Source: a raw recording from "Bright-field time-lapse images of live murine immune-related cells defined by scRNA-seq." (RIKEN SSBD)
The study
The depositors filmed single live mouse cells, then isolated each with an automated cell picker and assigned its type by single-cell RNA sequencing. One set covers three cell lines (T cell, leukemia, hematopoietic progenitor), imaged as a mixture (inferred from the file name); another covers primary blood CD4+ T, CD8+ T and B cells.

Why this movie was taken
It is one of many recordings in a collection pairing label-free images of live cells with sequencing-defined types; it was not chosen for a particular event and may be uneventful. The central cell is assigned to the leukemia line; any other cell in view is of unknown type. Greyscale bright field, one focal plane, 20x objective; brightness is optical contrast and depends on focus, not a reporter. 30 frames, 1 min apart, 0 to 29 min. The field is 32 x 32 µm, enlarged 4x to 0.08 µm per pixel, with fixed contrast and no averaging. The crop appears to be re-centred on the cell in each frame (inferred), so travel cannot be measured and surroundings may shift. No treatment or control is recorded; medium, temperature and substrate are unknown.

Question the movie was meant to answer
No specific question is recorded; descriptively, what do the cell's shape, outline and visible texture do over 29 min, if anything?

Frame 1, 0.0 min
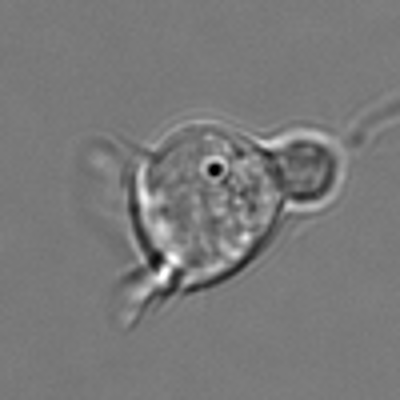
The subject is a single mouse leukemia cell, a blood-lineage cell kept alive in label-free culture and later typed by its RNA. In leukocytes generally, a thin actin cortex under the plasma membrane, tensed by myosin, holds the body round. Branched actin pushes out sheets and ruffles, and where the cortex weakens or detaches, internal pressure can inflate a bleb. The recording applies no recorded challenge, so it probes how this surface and the cytoplasm behave on their own over half an hour.

The cell is polarised rather than a plain sphere. Its body, about 12 µm across, extends a faint, out-of-focus veil on one flank and a pleated projection nearby, probably lamellipodia or ruffles rising out of the focal plane. Opposite, it carries a smooth knob about 4–5 µm wide, which could be a large bleb, a uropod-like rear or an attached fragment; a thin strand lies just beyond it, possibly a retraction fibre. The cytoplasm is granular, consistent with organelles and vesicles, especially on the knob side, and the body keeps a continuous edge, with no sign of collapse. One sharp, round inclusion about 1 µm wide may be a lipid droplet or vacuole, or a particle on the surface.

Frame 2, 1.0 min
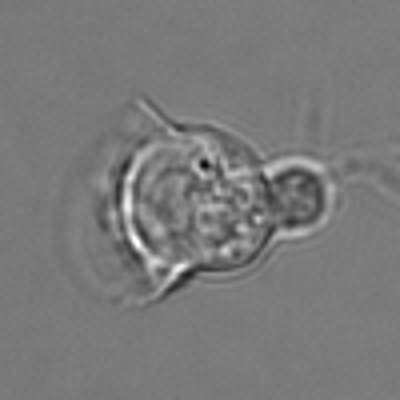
The cell is remodelling its protrusive side within a minute. The faint veil and separate pleat have given way to one broad fan spanning the flank opposite the knob, reaching about 5 µm beyond the body and bounded by two straight, sharp edges. Fast remodelling into a sheet like this is best explained by branched actin growing under the membrane, with the edges being folds or stiffened margins. Much of the fan lies outside the focal plane, so part of its apparent growth may be tilt.

The knob keeps its size and smooth outline, and the body now tapers into it. That favours a stable, uropod-like rear over a fresh bleb, which in other cells usually retracts within a minute or two, though an attached fragment remains possible. Granules crowd the knob side, while a smoother rounded zone behind the fan may be the nucleus. This is the layout of a front-to-rear polarised leukocyte, but re-centring hides any actual crawling.

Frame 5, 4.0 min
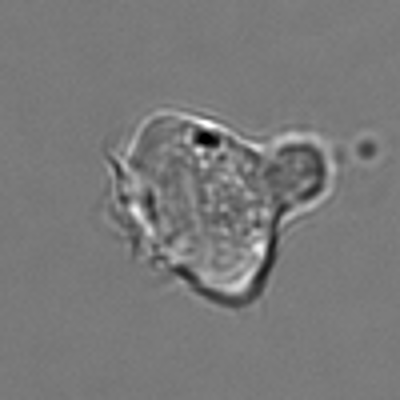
The cell is dismantling and rebuilding its protrusive side rather than keeping one steady front. By 2 min the broad fan has shrunk and folded, by 3 min thick ridges jut about 4 µm from the same flank, and by 4 min only a short crumpled margin remains. This fits ruffling: branched actin pushes membrane out, and sheets that fail to anchor fold back, though tilt may hide some of them.

Between 3 and 4 min the round body turns roughly triangular as smooth lobes bulge on both sides of the ruffles. They could be new lamellae or pressure-driven bulges where the cortex has relaxed.

The knob persists. Its sharp boundary with the body fades by 4 min, so the cytoplasm looks continuous, favouring a uropod-like rear over a fragment, although overlap could mimic this. The dark inclusion now looks elongated, almost 2 µm long, so it is probably a paired or rod-shaped body turned into view, rather than a single droplet.

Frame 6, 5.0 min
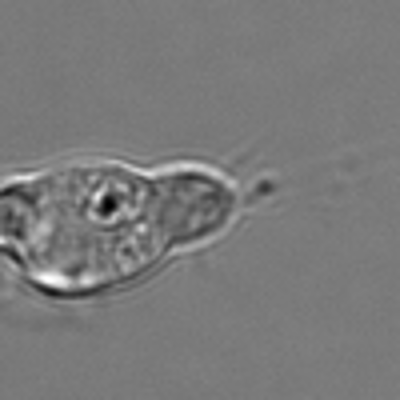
The cell has stretched from a triangular body into a long, tapered form within a minute, the shape of a leukocyte extending along one axis. It narrows to a neck about 4–5 µm wide on the former ruffling side, where it leaves the field, so whether a new front lies beyond is unseen. Actin-driven extension at that end with myosin squeezing the flanks could produce this, though rolling of the cell may contribute.

The knob has widened at its base into a blunt cone with cytoplasm continuous with the body, further favouring a uropod-like rear over an attached fragment. Several fine strands trail behind it, probably retraction fibres still adhering to the substrate; the dark bead just beyond the tip, present earlier, now appears tethered to it. This suggests a rear under tension, but a shifting crop prevents measuring travel.

The dark inclusion has gone from the margin to mid-body, among granules, and looks compact again, consistent with flowing cytoplasm or cell rotation.

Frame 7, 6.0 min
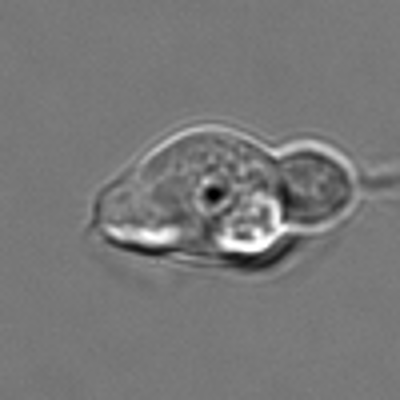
The cell has rounded its rear into a distinct knob, while no broad sheet is visible at the opposite end. The blunt cone of 5 min is now a smooth knob about 6 µm across, set off by a notch on one flank, and the body, now wholly in view and about 21 µm long with the knob, tapers forward to a small blunt tip. The neck is still about 6 µm wide, much as it was a minute earlier, so the rear has changed shape without being clearly pinched. Cortical tension pressing the rear cytoplasm toward a sphere could do this. A strongly refracting bulge lies across the other side of the neck and makes much of the border there, so a body lobe overlapping the rear is the simplest reading, although an attached fragment remains possible.

One thicker strand now trails from the knob instead of several fine ones, perhaps because retraction fibres bundled or some detached. The granules stay gathered between the dark inclusion and the neck, so front-rear organisation persists. The bulge may be cortex lifted by displaced cytoplasm, though tilt would also brighten it.

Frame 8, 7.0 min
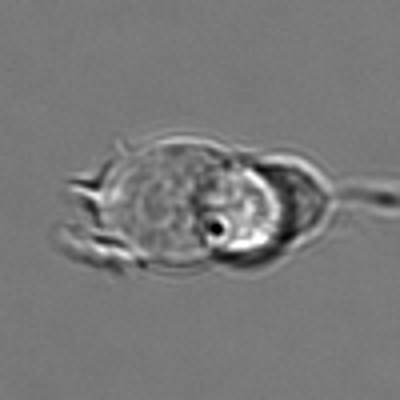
The cell has resumed ruffling at its front while its body bulges over the rear. The narrow tip of 6 min has broadened into a rounded margin bearing several folded or pointed projections about 2–4 µm long, probably actin-driven ruffles.

The refracting bulge beside the neck has become a dome spanning most of the rear body, its curved edge bordering the rear. Only about 4 µm of the knob's length now shows behind it, but the knob has kept its full width of about 6–7 µm, so the dome more likely covers its base than the cell has drawn it in. The dome is probably a lobe of body cortex raised by internal pressure, or a body that has tipped over the rear; one focal plane cannot separate these. The knob's end comes to a slight point where it meets the trailing strand, as expected of a rear held by an adhesive tether. Re-centring hides whether the cell advanced.

The dark inclusion now sits nearer one flank, beside the dome, so the contents have shifted or the cell has rolled. A faint rounded contour farther forward may belong to the nucleus.

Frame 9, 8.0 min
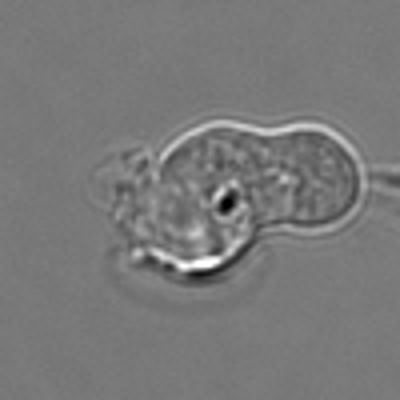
The cell has swollen its rear, which now reads as one compartment with the body. The knob has become a smooth, rounded lobe about 8 µm across, up from 6–7 µm, joined to the body by a waist almost as broad. Granules lie on both sides of the waist, with no border across it, which is the strongest evidence yet against an attached fragment. Probably cortical tension over the body pushed cytoplasm backward through an open waist, though rolling could also expose more of the lobe. The strand still meets the rear, so the tether appears to have survived.

The refracting dome is gone, leaving the base of the rear uncovered; a similar edge now curves along one body flank, fringed by a faint out-of-focus veil reaching about 3 µm beyond it, suggesting that the body has shifted or rolled and that a thin sheet has spread from that flank. The dark inclusion again looks elongated, supporting reorientation. At the front, the pointed ruffles have given way to a thin, rough margin with a faint edge, probably a low lamella or collapsed ruffles.

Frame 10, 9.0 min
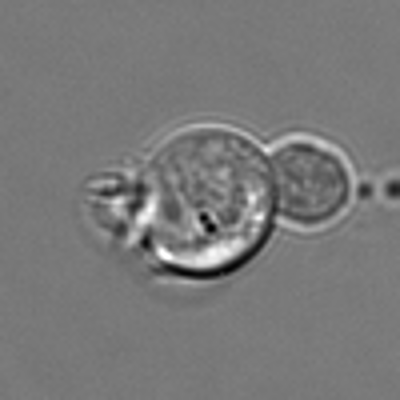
The cell has constricted its waist and rounded up its body. The waist has narrowed from about 8 to 5.5 µm, the rear lobe has shrunk from about 8 to 7 µm across, and the body is nearly spherical, about 12 µm across. Actomyosin tension at the neck and around the body cortex could do this, driving some rear cytoplasm forward. The body's rim now runs unbroken across the neck, probably because the rounded body overlaps the lobe in height, so this border does not overturn the continuity seen at 8 min.

At the front, the thin rough margin has gathered into compact, strongly refracting ridges about 4–5 µm long, consistent with actin-rich ruffles folding upward. The inclusion resolves into two touching beads, each under 1 µm, confirming the paired body suspected at 4 min; its identity remains unknown. The trailing strand now appears as separate beads, perhaps a membrane tether pearling, though a focus shift could hide the links between them.

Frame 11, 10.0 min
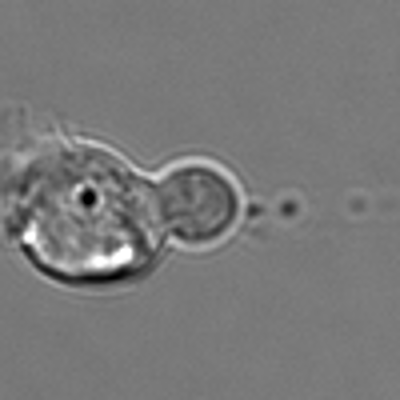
The cell is opening a thin sheet at one shoulder of its front while tightening its neck. A blurred veil with a few fine spikes now fringes that shoulder, probably an actin-rich sheet spreading above the focal plane. The view has moved toward the rear, so most of the place where the compact ridges stood at 9 min is outside the field; dark folds still line the visible front edge, so the ridges may well persist.

The rear lobe stays about 7 µm across, but the neck has narrowed slightly, from about 5.5 to 4.5 µm, and the body now tapers into it. The rim that crossed the neck has gone, and only a faint band remains, as expected if it was overlap; the lobe persists as part of the cell.

The paired beads now appear as one dark spot about 1.4 µm wide, probably one above the other, so the pair turned.

More beads are now in view, in a line reaching about 11 µm behind the lobe, which suggests a long, pearled tether or a trail of shed membrane. The nearest two keep almost the same distance from the lobe, so the rear has hardly moved relative to them.

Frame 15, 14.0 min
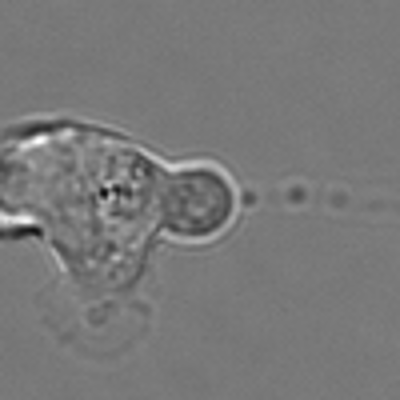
The cell is redirecting its protrusions while holding its rear almost unchanged, as if several fronts compete while one contracted pole persists. From 11 to 13 min the body swells toward one flank until it is about 15 µm long across its axis. By 14 min that lobe has withdrawn, a new lobe has pushed out the opposite flank, ending in a faint rounded veil about 8 µm wide, and a broad arm leads forward out of the field. Shifting actin assembly, with cortical tension driving cytoplasm into weaker regions, probably explains the switch, although rolling may contribute.

At 12 min a smooth oval zone sits ahead of the granules, strengthening its identification as the nucleus; the granules and paired inclusion gather between it and the neck.

The rear lobe stays about 5–6 µm across. Its tip points toward the strand at 11–13 min, then rounds, suggesting varying tether tension. Beads intermittently merge into wavy segments, favouring a pearled tether over separate shed particles.

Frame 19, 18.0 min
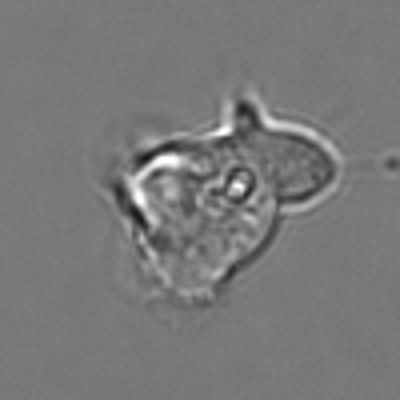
The cell tried two opposing fronts at right angles to its rear axis, then withdrew both. By 15 min lobes bulged from both flanks, one ending in a fine spike; by 16 min one had collapsed into a thick ridge and the leading margin was scalloped. At 17 min two arms stretched the cell about 24 µm from tip to tip, and by 18 min it was a compact body about 12 µm across, with folded ridges at the front and a short stub beside the neck, probably an arm remnant. The smooth inward-curving edge between one arm and the rear at 17 min suggests cortical tension between adhesion sites. Losing their grip, with myosin contraction, could explain the one-minute collapse.

The rear became a cone at 17 min, then an oval. A tether bead stays about 4 µm from its tip, so the rear holds position relative to the tether while the body remodels. The nearer bead has vanished, perhaps reabsorbed. The paired inclusion turned from dark to bright, so it probably changed height, consistent with refractile droplets.

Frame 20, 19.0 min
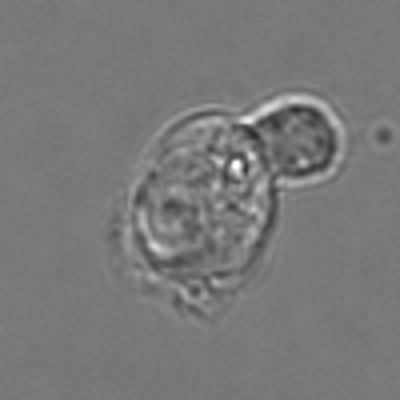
The cell has finished withdrawing its side arm and rounded up, returning to the two-part form with a narrowed neck seen at 9 min. The stub beside the neck is gone, the angular body has become a smooth oval about 12 by 13 µm, and the neck has tightened from about 7 to 5.5 µm in front of a rear lobe that has itself rounded and swollen to about 7 µm. Probably cortical actomyosin tension rose once the arms lost their hold, reabsorbing the remnant, squeezing the neck and pushing some cytoplasm into the rear; the body rim also overlaps the junction, so part of the narrowing may be apparent. The recurrence suggests this is a contracted state the cell returns to between bouts of protrusion.

The thick frontal ridges have flattened into the outline, leaving a crumpled fringe about 3 µm deep opposite the rear, so ruffling continues but over a smaller area.

A rounded zone behind the front margin may be the nucleus, with granules and the still-refractile inclusion between it and the neck. The tether bead remains about 4 µm from the rear, although the connecting strand is no longer resolved.

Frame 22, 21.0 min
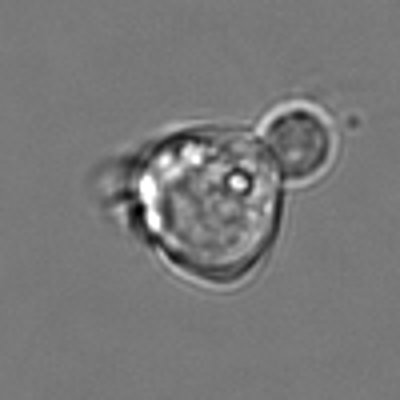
The cell briefly lengthened its body and then drew it back, while its neck stayed narrow throughout. At 20 min granular cytoplasm ran from body to rear lobe without a border, thick refractile ridges lined one frontal flank, and a narrow process left the field. By 21 min that process had withdrawn and its margin was smooth, while the ridges were now farther round the front, beside a blurred projection reaching about 4 µm. Probably actin assembly shifted sideways as contraction rounded the body, though rolling could carry the ridges too. The neck measured about 4.5 µm at both times, so the body can extend without the neck opening.

The rear lobe shrank gradually from about 7 to 6 µm between 19 and 21 min, probably under cortical tension. Yet the gap to the tether bead closed from about 4 to 3 to 2 µm, so the rear's steady position relative to the bead, noted earlier, no longer holds. Shrinkage alone would widen the gap; the tether may be shortening, or the rear has slid toward the bead. A faint strand at 20 min still linked this bead to a farther one, so that part of the tether had survived.

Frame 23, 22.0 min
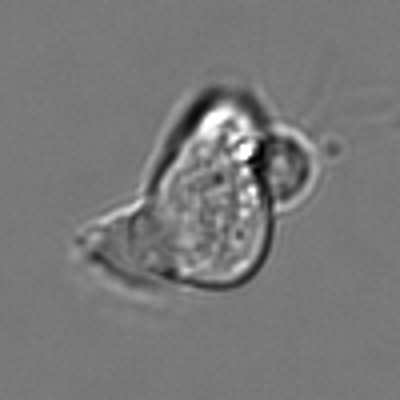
The cell has broken out of its rounded state and spread a new front within a minute, continuing the cycle of contraction and protrusion. The frontal ridges and blurred projection of 21 min have given way to a smooth, granule-poor wedge about 6 µm long with crisp edges, probably an actin-rich lamella now lying flat near the focal plane. Granules remain in the body, as expected if dense actin excludes organelles.

The body has lengthened to about 16 µm, and a strongly refracting shoulder bulges beside the rear. This is probably a thick lobe pushed up by cortical tension, though rolling could contribute. The rear lobe keeps its roughly 5–6 µm diameter but is partly hidden at the neck, so the body more likely overlaps it than absorbs it.

The tether bead stays about 2 µm from the rear, so its approach has paused. Several faint strands are visible beyond it, consistent with retraction fibres. A bright body at the neck may be the paired inclusion or a membrane fold.

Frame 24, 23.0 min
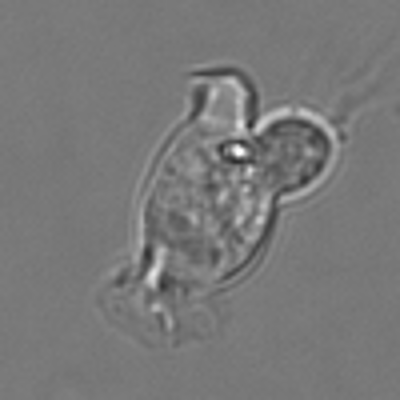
The cell has uncovered its rear while pushing out two protrusions. The body rim that hid the base of the lobe is gone and granular cytoplasm runs into it across a neck about 5.5–6 µm wide, which supports overlap at 22 min and a lobe that belongs to the cell. The lobe itself is still about 6 µm across, so it has come back into view rather than refilled, probably as the thick shoulder flattened or the body tipped off it.

The tether bead now almost touches the lobe and has come about 1 µm nearer its centre. Since the lobe did not swell, the tether has probably shortened or the rear has slid toward the bead; the wavy strand beyond it persists.

The thick shoulder has become a clear, square-ended flap about 5 µm wide, granule-poor and probably actin-rich. The flat frontal wedge has been replaced by a faint, crumpled veil about 9 µm wide with a refractile fold, so that lamella was short-lived.

The bright body near the neck is now a discrete oval among the granules, favouring the paired inclusion over a membrane fold.

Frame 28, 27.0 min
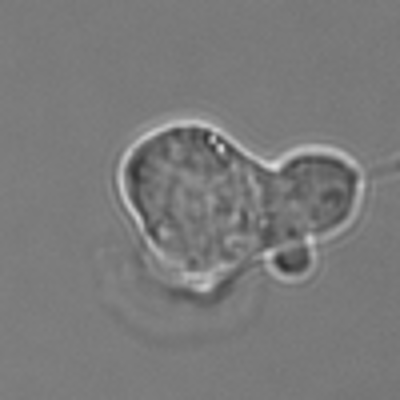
The cell swapped its fronts for a flank arm, then drew it in within a minute, as at 18 min. By 24 min the square flap had gone and the rear had become two joined lobes about 10 µm long, so cytoplasm, perhaps with resorbed flap, filled the waist. At 25 min the body was angular with a flank lobe, which by 26 min was a thick, granule-filled arm about 10 µm long while other margins smoothed.

By 27 min the body is round, but the waist is about 7 µm wide with granules across it, so body rounding and neck pinching are separable, unlike the single contracted state suggested at 19 min. A smooth, round bud about 3 µm wide sits where the arm was, either its remnant or a pressure-driven bleb. A faint veil about 13 µm wide shows protrusion continues.

The inclusion, again two beads, stayed on the flank opposite the arm from 25 to 27 min, arguing against large rolling. The rear's tip points into the surviving strand, consistent with tension.

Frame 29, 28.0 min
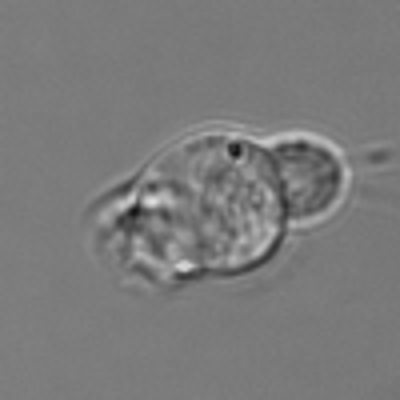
The cell has returned its protrusion to the end opposite the rear, while the body has probably lifted relative to the rear lobe. The faint side veil has largely gone, and a crumpled front of thick, refractile folds now reaches about 4 µm beyond a rounded body about 12 µm across, consistent with actin-rich ruffles rising out of the focal plane.

The body rim and paired inclusion have turned from bright to dark while the lobe keeps its bright rim, so a general focus shift is unlikely. The body edge now crosses the junction, but the waist has hardly narrowed, so overlap explains this border better than a new pinch. The inclusion stays on its flank, now a single spot, suggesting tilt rather than a large roll.

The bud beside the neck has disappeared within a minute, probably reabsorbed, though the body could hide it. Several fine strands and a bead about 2 µm from the lobe show that the rear attachments persist.

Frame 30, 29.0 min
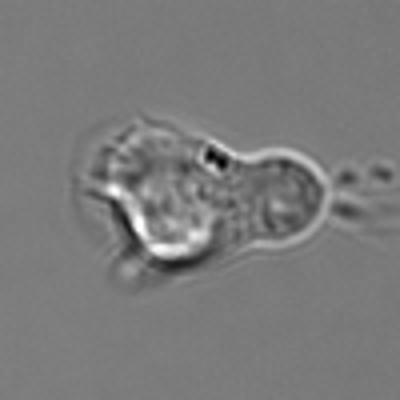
The cell has settled its body back in line with its rear, so the two again read as one compartment. The body edge that crossed the junction at 28 min has gone, granules run through a waist still about 7 µm wide, and one smooth rim passes from the flank onto the lobe. This supports overlap rather than a pinch at 28 min, and a rear lobe that belongs to the cell.

The thick frontal folds have reorganised into a scalloped, spiky margin and a strongly refracting ridge about 10 µm long on the flank opposite the inclusion. A faint sheet and small knob lie outside this ridge, so it is probably a raised body edge above a thin lamella, shaped by actin assembly and cortical tension.

The inclusion again shows two beads on its usual flank, consistent with tilt. Three beads on roughly parallel strands now trail the rear, the nearest about 1 µm away, so attachments persist. The recording ends with protrusion still cycling around a lasting front-rear axis.

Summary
This mouse leukemia cell behaves like a polarised leukocyte: an unstable protrusive front and flanks, a granular body, and a lasting rear lobe trailing beaded strands. Probably branched actin pushes out sheets and ruffles, while cortical actomyosin retracts them, rounds the body and moves cytoplasm through the neck. In other leukocytes, Rac-driven actin assembly at the front and RhoA/ROCK-driven contraction near the uropod make this axis [PMC7073024].

Fans and ruffles rose and folded from 0 to 4 min, then the cell stretched at 5 min and rounded its rear at 6 min. A body dome covered the base of the rear at 7 min; the rear swelled at 8 min, and the waist narrowed at 9 min. From 11 to 18 min protrusions shifted between flanks, two arms spanning about 24 µm at 17 min before collapsing within a minute. The cell rounded at 19 min, spread a thin wedge at 22 min, and withdrew another arm between 26 and 27 min. At 29 min it still had a ruffled front, a rear lobe joined by a broad waist, and trailing strands. It showed no sign of collapse or division.

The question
The movie answers the descriptive question clearly for shape and outline, and partly for texture. The body alternates between rounded (0, 9, 19 min), elongated (5, 6 min) and branched (15, 17 min) forms, with protrusions changing from minute to minute. The rear lobe persists while its width varies between about 5 and 8 µm, and its neck ranges from about 8 µm (8 min) to 4 µm (13 min) and back to about 7 µm (27 to 29 min). Granules mostly lie between the probable nucleus and the rear, and the paired inclusion moves and changes contrast.

Two other leukemia-line cells in the collection show a similar ruffled front and tapered rear, and one trails fine strands, while a third stays mostly round; polarity is therefore neither peculiar to this cell nor universal in the line. With one focal plane, tilt, rolling and overlap can mimic some changes. Re-centring hides travel, and the view sometimes centres on the rear lobe and cuts off the front (5, 10 to 15, 20 and 24 min). Without labels the movie cannot establish molecular causes.

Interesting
1. The rear lobe outlasts every front and swells at 8, 19 and 27 min. It could be a uropod acting as a cytoplasmic reservoir. I am fairly confident it belongs to the cell, but less sure that actomyosin drives the neck. Imaging labelled myosin and ERM proteins in three dimensions, with and without a ROCK or myosin inhibitor, would test this.

2. Beaded strands trail the rear, and beads sometimes merge into wavy segments (11 to 14 min). A bead stayed about 4 µm from the rear tip from 15 to 19 min, then the gap closed to about 1 µm by 23 min, so the tether shortened or the rear slid toward it. The strands could be retraction fibres, pearling membrane tethers or migrasome-like swellings; a sudden rise in tension makes pulled membrane tubes swell into such beads [PMC9950420]. I am confident of the beads, not their identity. A membrane dye, a tetraspanin-4 reporter and fixed-frame imaging would separate these.

3. Body shape and neck width can change separately: the body extends while the neck stays about 4.5 µm (20 min), and rounds while the waist stays about 7 µm wide (27 min). Body and neck tension may be controlled separately. My confidence is low to moderate because overlap alters the apparent neck. Volumetric imaging of myosin, with local optogenetic RhoA activation, would test it.

